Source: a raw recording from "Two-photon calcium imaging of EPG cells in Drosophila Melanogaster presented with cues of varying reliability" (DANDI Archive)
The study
The authors image EPG neurons, the head-direction (compass) cells of the Drosophila central complex, while head-fixed flies walk on an air-supported ball with visual and/or wind cues. They ask how cue reliability shapes the head-direction signal and how cues are combined and learned.

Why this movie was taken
It is one of many recordings, not chosen for what it shows, in which a closed-loop visual cue (moving with the fly's own turns) changes contrast every 200 s. Adult female, fly 3, 60D05/GCaMP7f; GCaMP7f brightens with calcium, a proxy for activity. The protocerebral bridge runs across the frame; each half maps the full circle of directions. Top: fluorescence, mean of 12 planes, so depth is lost. Bottom: same view, rise above each pixel's 20th percentile in this clip, more smoothed; leftover brain movement also shows there. Three volumes averaged per frame, about 0.33 s apart, 0 to 59.46 s. Darkness until 19.8 s, then dim stripe to the end. Heading was recorded every 1.5 s as cumulative degrees: 0 at 0 s, 47 at 15 s, 174 at 30 s, 196 at 45 s, 265 at 58.5 s, with turns both ways between. Rigid in-plane motion correction; fixed contrast; rotated 90 degrees, possibly mirrored; scale not recorded.

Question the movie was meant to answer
How does EPG activity in the bridge behave as the fly turns, in darkness and with a dim stripe?

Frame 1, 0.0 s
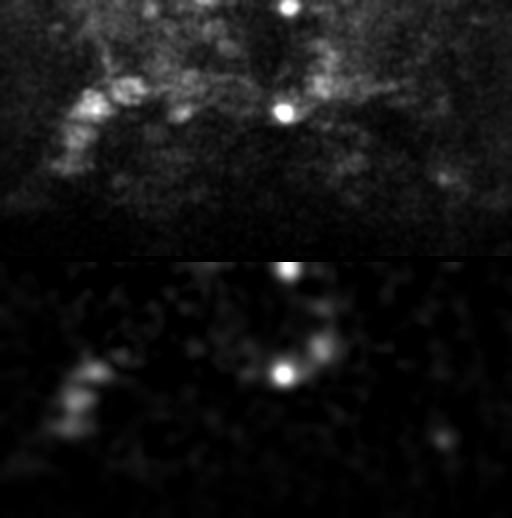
The compass system filmed here is the EPG neurons, which sample the ring of head directions in the ellipsoid body and send axons to the glomeruli of the protocerebral bridge. Each half of the bridge maps the full circle, so one heading should appear as two matched bumps of activity (PMC5440168). In other work, local excitation and broad inhibition, attributed to Delta7 or ring neurons (PMC10353971), keep the bump compact. PEN neurons shift it when the fly turns, and visual ring neurons anchor it to landmarks. The experiment asks how well the bump follows turning in darkness, on self-motion signals alone, and whether a dim stripe changes that after 19.8 s.

The fly is now in darkness, yet the EPG population is locally active: GCaMP7f is raised in about three neighbouring glomeruli of one outer arm, and again near the midline and just inside the opposite half. This spacing fits paired bumps. A fainter lateral spot in that opposite half may belong to the wrapped edge of the pattern. One bright glomerulus beside the outer group shows little rise above its own baseline, suggesting high expression or sustained calcium. The compact midline spot at the top edge lies off the bridge; it may be a neurite or cell body, and I leave it out of the bump reading. A single frame cannot show tracking.

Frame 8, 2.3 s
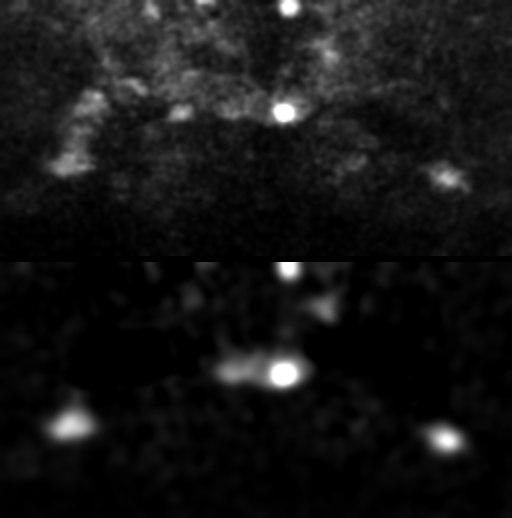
The EPG bump shifts around its ring in darkness as the fly turns. It first spreads briefly inward along the arm at 0.3 s. Mainly between 0.7 and 1.6 s, GCaMP7f falls in the inner glomeruli of that arm and concentrates at its outer tip, then largely holds. The opposite half's near-midline activity fades as its lateral spot strengthens, while calcium rises in medial glomeruli of the first half. Both halves therefore move the same way along the bridge and wrap from one end of their map to the other, as expected for one rotating heading estimate. This supports the earlier wrapped-edge guess.

The bump centre moves roughly 60 to 85 degrees, one to two glomeruli, while recorded heading rises from 0 to 37 degrees by 1.5 s. A turn relayed by PEN neurons is therefore the likely cause, although one turn cannot fix the map's direction and the bump moved somewhat further than the fly. The bright glomerulus beside the outer group has dimmed, so its signal was at least partly bump activity.

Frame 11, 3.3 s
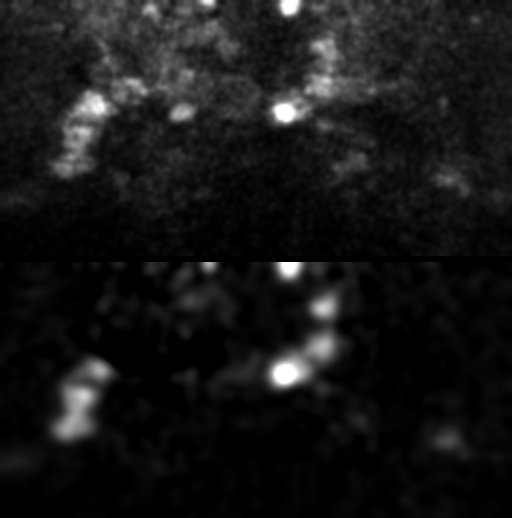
The EPG bump reverses and moves back along its ring, still in darkness. It first goes slightly further the old way: at 2.6 s the first arm's outer tip dims while its medial glomeruli and the opposite half's lateral spot brighten. By 2.9 s calcium is spreading inward along that arm again and appearing just inside the opposite half. By 3.3 s both groups are strong, while the medial glomeruli and lateral spot have nearly faded. Both halves again shift together and wrap, restoring much of the 0 s pattern.

This coordinated return of about 65 degrees, one to two glomeruli, favours a movable heading estimate over unrelated flicker. Heading at 3.0 s is 46 degrees, only 9 above its 1.5 s value, so the first turn has nearly ended; a turn back, with the opposite set of PEN neurons pushing the bump, is likely but falls between samples, and drift remains possible. Old and new sites overlap at 2.9 s, probably because GCaMP7f decays slowly and volumes are averaged, so the bump itself may have moved faster.

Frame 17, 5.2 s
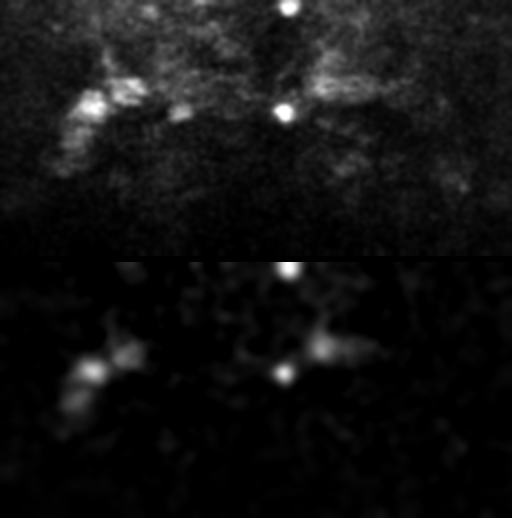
The EPG bump keeps moving in the same direction around its ring, but more slowly and with falling amplitude, as the fly turns back. In the first arm, GCaMP7f drains from the outer tip, mostly by 4.2 s, while the next glomerulus inward appears faintly at 3.9 s and is clear by 4.6 s. In the opposite half, near-midline activity weakens and calcium spreads laterally, away from the midline, as the faint far-lateral spot fades. The paired shift is again in one direction along the bridge, by about 55 degrees in 2 s, a little over one glomerulus. A brief weakening of the advance at 4.9 s is too small to call a reversal.

Recorded heading falls from 46 degrees at 3.0 s to 12 at 4.5 s. The bump had moved outward while heading rose and now moves inward while it falls, so self-motion input through PEN neurons is the likely driver and pure drift is less likely. The sites overlap as one group weakens and the next is recruited, as expected for a locally self-sustaining bump. The dimmer bump may reflect slower turning, since the EPG bump grows with rotational speed in other work (PMC12724720).

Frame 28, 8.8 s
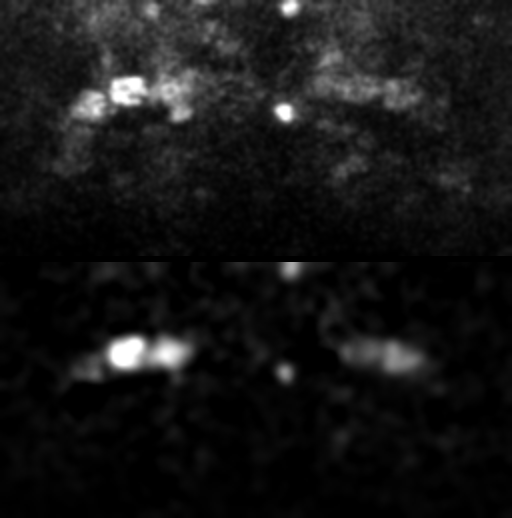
The EPG bump nearly fades, recovers, then swings rapidly both ways around its ring, still in darkness. Until 6.5 s it barely creeps inward along the first arm while GCaMP7f falls in both halves. By 7.2 s both brighten and the bump advances, recruiting another glomerulus inward in the first arm and more lateral ones in the opposite half. It then reverses: by 8.2 s calcium is at the first arm's outer end and against the midline in the other half, two to three glomeruli back. At 8.5 s old and new sites glow together, and by 8.8 s a strong bump sits in the first arm's inner glomeruli, about three glomeruli, or 140 degrees, away by the shorter route.

Heading is nearly flat at 12, 7 and 12 degrees from 4.5 to 7.5 s, which fits the pause and the faint bump. It then falls only to -10 by 9.0 s, yet the bump ends about 90 degrees inward of its 7.5 s place. The inward direction fits the earlier turns, but the size does not. Either fast opposing turns fell between samples, or the bump slipped and changed its offset from heading. Both halves shift together, which argues against unrelated flicker. The stronger first-arm signal may reflect uneven expression or imaging depth.

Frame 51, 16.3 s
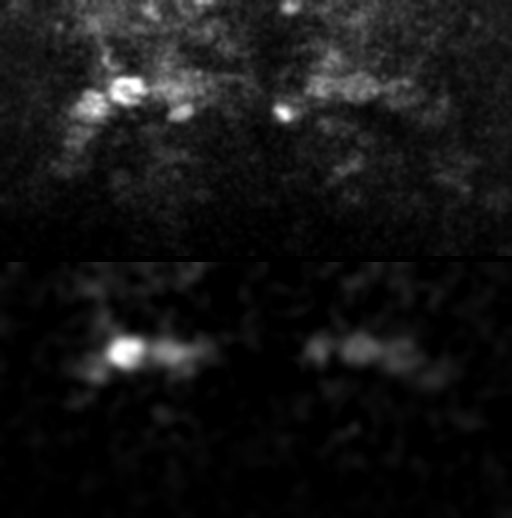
The EPG bump now swings back and forth over two to three glomeruli, roughly 110 degrees, while its amplitude rises and falls. By 10.5 s it has slipped outward in the first arm and toward the midline in the opposite half. By 11.4 to 12.1 s it has swung inward and lateral respectively, with strong GCaMP7f across the first arm's inner glomeruli. It is weaker and broad at 12.4 to 12.7 s, strong and inward again near 13.4 s, and by 15.0 s back at the first arm's third and fourth glomeruli from the tip and just off the midline opposite. By 16.3 s it has moved slightly inward and is dimmer.

The matched shifts alternate with the fly's own small turns: heading goes from -10 to 10, -13, 4 and 47 degrees between 9.0 and 15.0 s, and each rise goes with an outward swing and the fall with an inward one. This supports PEN-driven tracking in darkness, although the early swings are larger than the turns. By 16.5 s heading has reached 87 degrees without a matching outward move, so the bump lags or slips. The broad profile may be slow calcium decay trailing a moving bump rather than a wider heading estimate.

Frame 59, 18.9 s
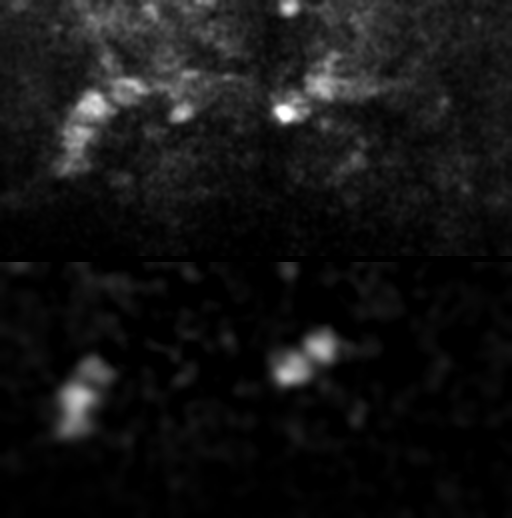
The EPG bump makes one more brief excursion, then swings back around its ring in two steps, still in darkness. It edges inward in the first arm and laterally opposite at 16.7 s, and has partly returned by 17.3 s. By 17.6 s GCaMP7f has moved to the first arm's outer glomeruli and toward the midline opposite. The pattern stays broad until 18.6 s, then by 18.9 s the inner sites clear and activity tightens at the first arm's outer end and against the midline. The overall outward shift is about three glomeruli, roughly 140 to 150 degrees.

Recorded heading rises from 87 degrees at 16.5 s to 140 at 18.0 s. An outward shift during rising heading matches the earlier turns, so the bump is probably catching up with a turn relayed by PEN neurons. From 13.5 to 18.9 s it has gone about 155 degrees outward while heading rose about 137, close to one-for-one tracking without vision. The broad phase lasts about 1 s but clears within one frame interval, so slow calcium decay alone explains it poorly; small reversals or weakly confined activity may contribute, with inhibition then sharpening the bump.

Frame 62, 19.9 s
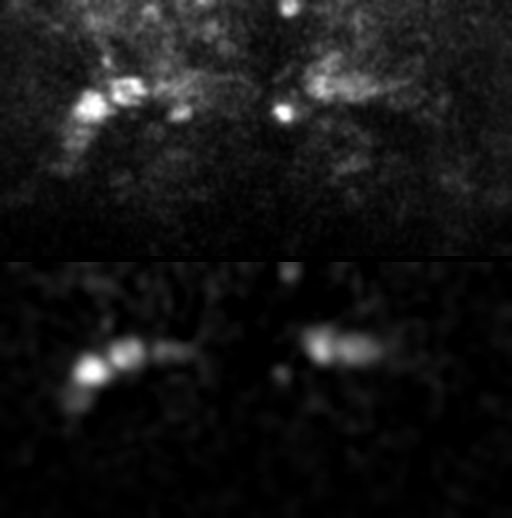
The EPG bump broadens and briefly splits, then re-forms one to two glomeruli further inward along the first arm and more lateral in the opposite half, as the dark period ends. At 19.3 s GCaMP7f weakens at the first arm's outer end while a second, separate group appears in its inner to medial glomeruli. A faint more lateral signal appears opposite, which matches that second group. By 19.6 s activity spans much of both halves, then by 19.9 s it tightens and its peak in the first arm brightens.

The shift is about 70 degrees. Two routes fit. The bump may have shifted the short way while inhibition briefly confined it poorly, or it may have swept the long way, through the wrapped edge, which would require a very fast turn. Recorded heading is 140 degrees at 18.0 s and 141 at 19.5 s, so a small back-and-forth movement is the simpler reading. The change began before the stripe appeared at 19.8 s, so visual ring neurons did not trigger it, and one frame after onset is too little to show anchoring.

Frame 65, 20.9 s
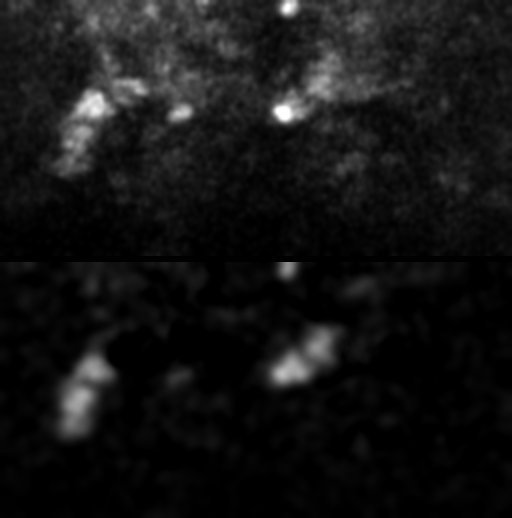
The EPG bump moves smoothly back around its ring in the first second after the dim stripe appears, undoing most of the shift seen at 19.6 to 19.9 s. By 20.3 s the first arm's inner glomeruli are losing GCaMP7f signal and a faint signal appears against the midline in the opposite half. At 20.6 s the first arm's outer glomeruli strengthen, and by 20.9 s activity sits at the outer end of that arm and against the midline opposite. Both halves move together by about one to two glomeruli, roughly 45 to 90 degrees. The first arm's peak dims as calcium spreads more evenly over its outer glomeruli.

Adjacent glomeruli take over in order and the bump never splits, so PEN-driven rotation during a turn is the simplest explanation. Visual ring neurons could instead be pulling the bump toward a stripe-anchored position. The bump made similar swings in darkness, so this timing alone does not show visual anchoring.

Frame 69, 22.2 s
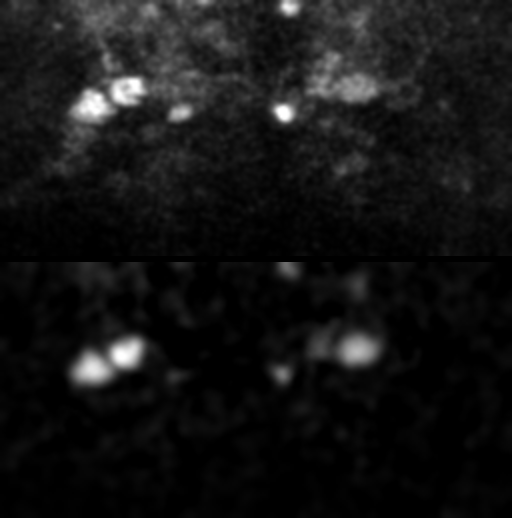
The EPG bump finishes its outward swing, then reverses and rotates quickly back, about two seconds after the stripe appears. At 21.2 s it sits furthest out: the first arm's third glomerulus from the tip dims, while the opposite half's midline glomerulus brightens. By 21.6 s the first arm is dim and broad, with a glomerulus further inward joining. By 21.9 s GCaMP7f is concentrated in that arm's inner pair and spreads laterally in the opposite half, and by 22.2 s both outer sites in the arm have gone dark. The net shift is about two glomeruli, roughly 100 degrees, mostly within 0.6 s.

Recorded heading falls from 157 degrees at 21.0 s to 107 at 22.5 s, so the bump again moves inward while heading falls, as it did in darkness; PEN input during a real turn is the likely driver. The broad stage probably averages sites being left with sites being recruited. The opposite midline glomerulus still glows, detached from the new peak, probably because calcium decays slowly in a strongly labelled glomerulus. Because the same coupling held without vision, this swing does not isolate a stripe effect.

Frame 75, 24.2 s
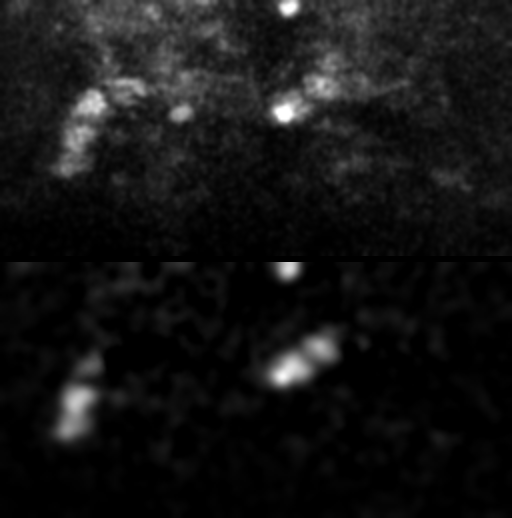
The EPG bump holds still for about 1.3 s, then jumps outward by about two glomeruli, roughly 90 degrees. Until 23.5 s the first arm's inner pair stays bright, with only small exchanges of strength, while the opposite half's matching activity dims and broadens. By 23.8 s the next glomeruli toward the first arm's tip and against the midline opposite are recruited. By 24.2 s the inner site has gone, and GCaMP7f is raised at the tip and near the midline.

The hold suggests a pause in turning, with recurrent excitation sustaining the bump; the dim stripe may help, though the bump also held briefly in darkness. Recorded heading rises from 107 degrees at 22.5 s to 163 at 24.0 s, so the jump probably reflects that turn, relayed by PEN neurons, in the same outward sense as earlier rises. Only the opposite half broadened, so weak signal or uneven expression is likelier than a wider heading estimate. The detached midline signal of 22.2 s faded by 22.9 s, which supports slow calcium decay.

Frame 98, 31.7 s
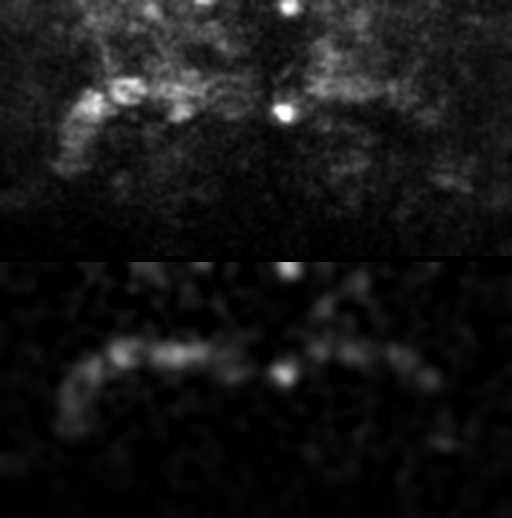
The EPG bump follows the fly's turn outward to the wrapped edge of its map, comes back, then loses its compact shape. By 26.8 s GCaMP7f is confined to the first arm's tip, the opposite midline glomerulus and a far-lateral spot on that side, with faint medial signal in the first half. By 28.1 s the lateral spot is fading and activity spreads back inward. After a small outward step at 30.1 s it moves inward by 31.0 to 31.4 s. By 31.7 s the peak lies in the first arm's inner and medial glomeruli and more laterally opposite, but is dim and spread over most of the bridge.

Recorded heading goes from 163 degrees at 24.0 s to 235 at 27.0, 177 at 28.5, 174 at 30.0 and 143 at 31.5 s, and the bump moves outward and back in step. Compared with 15.0 s, heading at 30 s is 127 degrees further on and the bump is about 120 to 155 degrees further outward. The offset between bump and heading was therefore roughly kept across the change from darkness to dim stripe, so the stripe did not visibly reset the compass. The breadth at 31.7 s may be a fast turn blurred by averaging and slow calcium decay, or weak inhibition.

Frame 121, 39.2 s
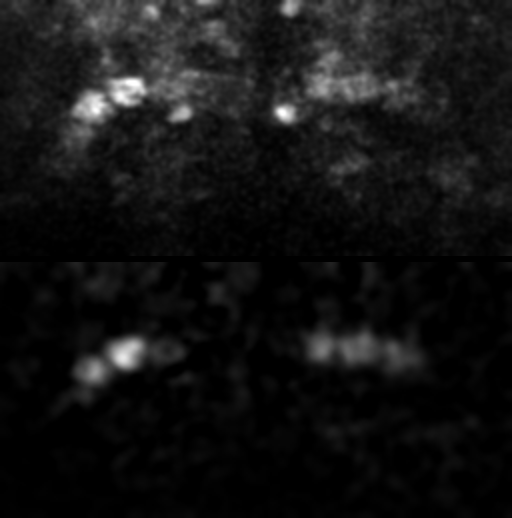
The EPG bump is dim and moves widely around its map until about 35 s, then settles into a more stable state. At 32.0 s GCaMP7f is back in the first arm's outer glomeruli and at the midline. By 32.3 s the tip, midline and far-lateral sites glow, and by 32.7 to 33.0 s activity is strongest in the first arm's inner and medial glomeruli and far out in the opposite half. That order favours travel outward through the wrapped edge. By 34.3 s the outer arm and the midline glomerulus are lit again, and by 35.0 to 35.3 s the bump is bright and narrow at the first arm's inner glomeruli and more lateral opposite. It then moves back and forth over one to two glomeruli until 39.2 s, broadening at 37.9 and 38.6 s.

Heading goes from 143 degrees at 31.5 s to 173 at 33.0 and 215 at 34.5 s, an outward-going turn far smaller than the bump's path. The estimate therefore probably overshot or slipped while the bump was weak, and its offset from heading changed. The later stability fits slow turning, since heading falls only from 199 to 169 degrees between 36 and 39 s; recurrent excitation and inhibition would hold the bump, and stripe input may help, but this does not isolate it.

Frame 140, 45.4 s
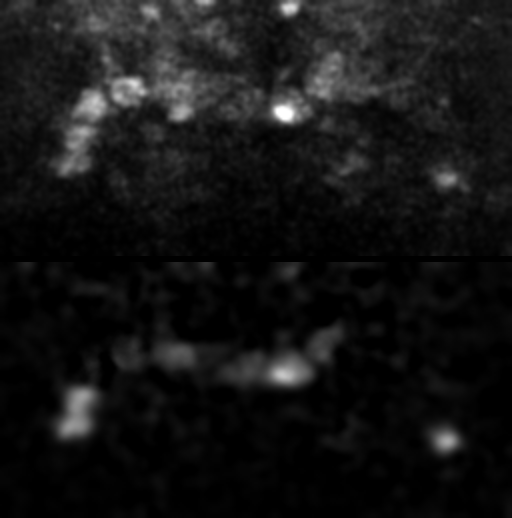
The EPG bump stays within one to two glomeruli for most of the time until 44.4 s, then sweeps outward to the wrapped edge of its map within about 1 s. At 40.2 s it moves inward along the first arm and laterally opposite, with strong GCaMP7f. At 42.1 to 42.5 s it dips outward by about two glomeruli and becomes dim and broad, then is compact again at 43.5 s. At 44.1 to 44.4 s it weakens and moves inward. At 44.8 s the first arm's third and fourth glomeruli from the tip light, by 45.1 s activity reaches the tip and the opposite midline glomerulus, and by 45.4 s it occupies the tip, the midline glomerulus and the far-lateral edge.

The outer glomeruli light in order, so the bump travelled outward down the arm; the faint inner and medial signal at 45.4 s is probably fading calcium. From 36 to 43.5 s heading ranged only between 157 and 199 degrees and the bump's small shifts mostly matched it, so slow turning explains the stable period. Heading then rises from 157 degrees at 43.5 s to 196 at 45.0 s. The outward direction matches, but the sweep covers over half a circle, so the weak bump overshot a modest turn. The earlier stability was not a lasting lock to the stripe.

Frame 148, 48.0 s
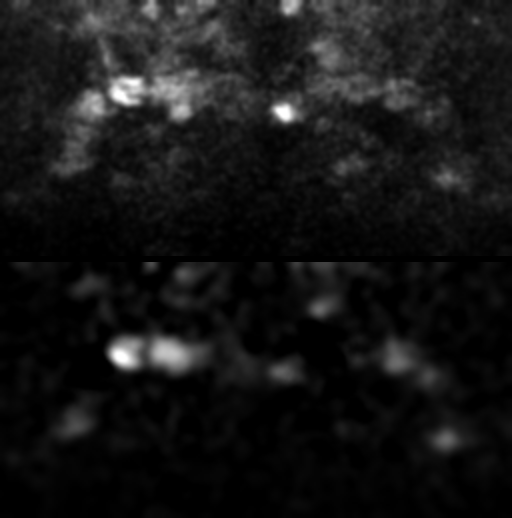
The EPG bump lingers at the wrapped edge of its map, then moves outward through the wrap toward the first arm's inner glomeruli. By 45.7 s the tip group dims and medial glomeruli strengthen, a small outward, wrapping step. At 46.4 s the inner pair and faint lateral sites opposite join, but by 47.0 s activity has fallen back to the medial, midline and far-lateral glomeruli. By 47.4 s medial and inner signals strengthen again, and by 48.0 s GCaMP7f is high in the inner pair and raised, more weakly, in the opposite lateral glomeruli, while tip, midline and far-lateral traces persist. The last step moves the bump centre by about 70 degrees.

A hesitant turn followed by a firmer one, relayed by PEN neurons, would give this order. Recorded heading does not show it: 206 degrees at 46.5 s and 190 at 48.0 s, close to the 196 at 45.0 s, while the bump ends about 95 degrees outward of its 45.4 s place. Fast turns between samples are possible; otherwise the bump slipped. Alternatively, two sites competed under weak inhibition until one won, since edge and inner signals coexist at 46.4 and 47.7 s.

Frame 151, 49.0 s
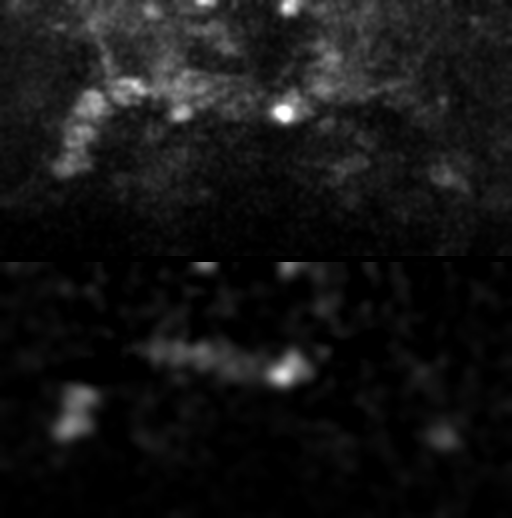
The EPG bump gives up the inner site within 1 s, and activity returns to the wrapped edge of its map. By 48.4 s GCaMP7f falls in the first arm's inner pair and in the matching lateral glomeruli opposite, while the first arm's two outermost glomeruli and the opposite midline glomerulus rise. At 48.7 s activity is spread along the inner and medial glomeruli to the midline, with the far-lateral spot strong. By 49.0 s the tip pair and midline glomerulus dominate, and the inner pair has faded to a faint trail.

The third glomerulus from the tip never clearly rises while the medial ones carry the signal, so the bump centre more likely moved inward, about 70 degrees through the medial glomeruli and the wrap, undoing its last step. Site competition settled by inhibition still fits, because edge signal was already present at 48.0 s. Heading rises from 190 degrees at 48.0 s to 229 at 49.5 s. Earlier rises went with outward motion, so this inward step does not follow the earlier coupling.

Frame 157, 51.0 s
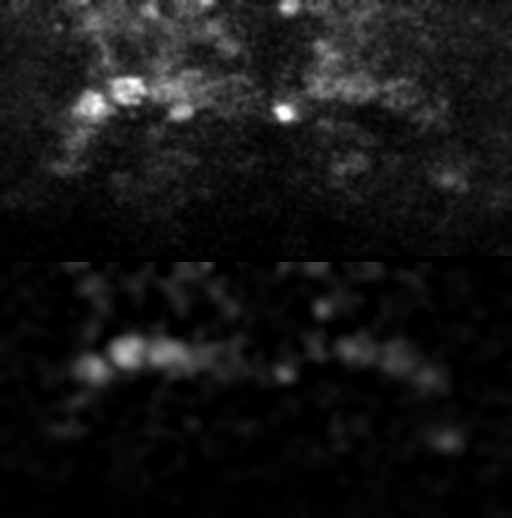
The EPG bump leaves the wrapped edge of its map and re-forms around the first arm's inner pair, apparently by continuing outward through the wrap. Until 49.7 s GCaMP7f slowly drains from that arm's tip pair while the opposite far-lateral spot strengthens. At 50.0 s the tip goes dark and the inner pair and medial glomeruli brighten, with lateral glomeruli recruited opposite. Activity then spreads outward in the first arm and toward the midline opposite. It is dim and broad at 50.6 s, then tightens by 51.0 s around the arm's third to fifth glomeruli from the tip.

The third glomerulus stays dark when the inner pair brightens and lights only later, which argues against an inward slide. The bump centre moves about 90 degrees outward, reversing the inward step of 48 to 49 s, so the two together are a back-and-forth swing rather than a full circle. A PEN-driven turn could produce it, but heading falls from 229 degrees at 49.5 s to 160 at 51.0 s, and earlier falls went with inward motion. Either fast turns were missed between samples or the compass no longer follows heading as before, despite the dim stripe.

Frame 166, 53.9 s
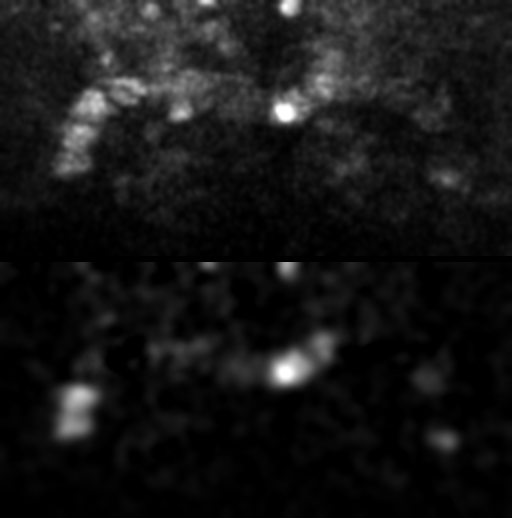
The EPG bump hovers around the first arm's inner glomeruli for about 2 s, then travels inward to the wrapped edge of the map within 1 s. It strengthens at the fourth glomerulus from the tip by 51.6 s, edges outward in that arm and toward the midline opposite by 51.9 s, becomes dim and broad at 52.3 s, and is back by 52.9 s. At 53.3 s the peak has moved inward to the first arm's fifth and sixth glomeruli and to far-lateral ones opposite. At 53.6 s the tip pair and opposite midline glomerulus brighten while weak activity still spans both halves. By 53.9 s the inner sites have cleared and the edge group is compact.

This order, with the third glomerulus never peaking as the tip takes over, favours an inward sweep of about 150 degrees through the medial glomeruli and the wrap. Site competition settled by inhibition remains possible, because the last step falls within one or two frames. Heading moves from 160 degrees at 51.0 s to 142 at 52.5 and 226 at 54.0 s, so a real turn of about 84 degrees accompanies the sweep. The bump moves inward as heading rises, the reverse of the pattern before 31.5 s, so stripe-anchored tracking is not supported.

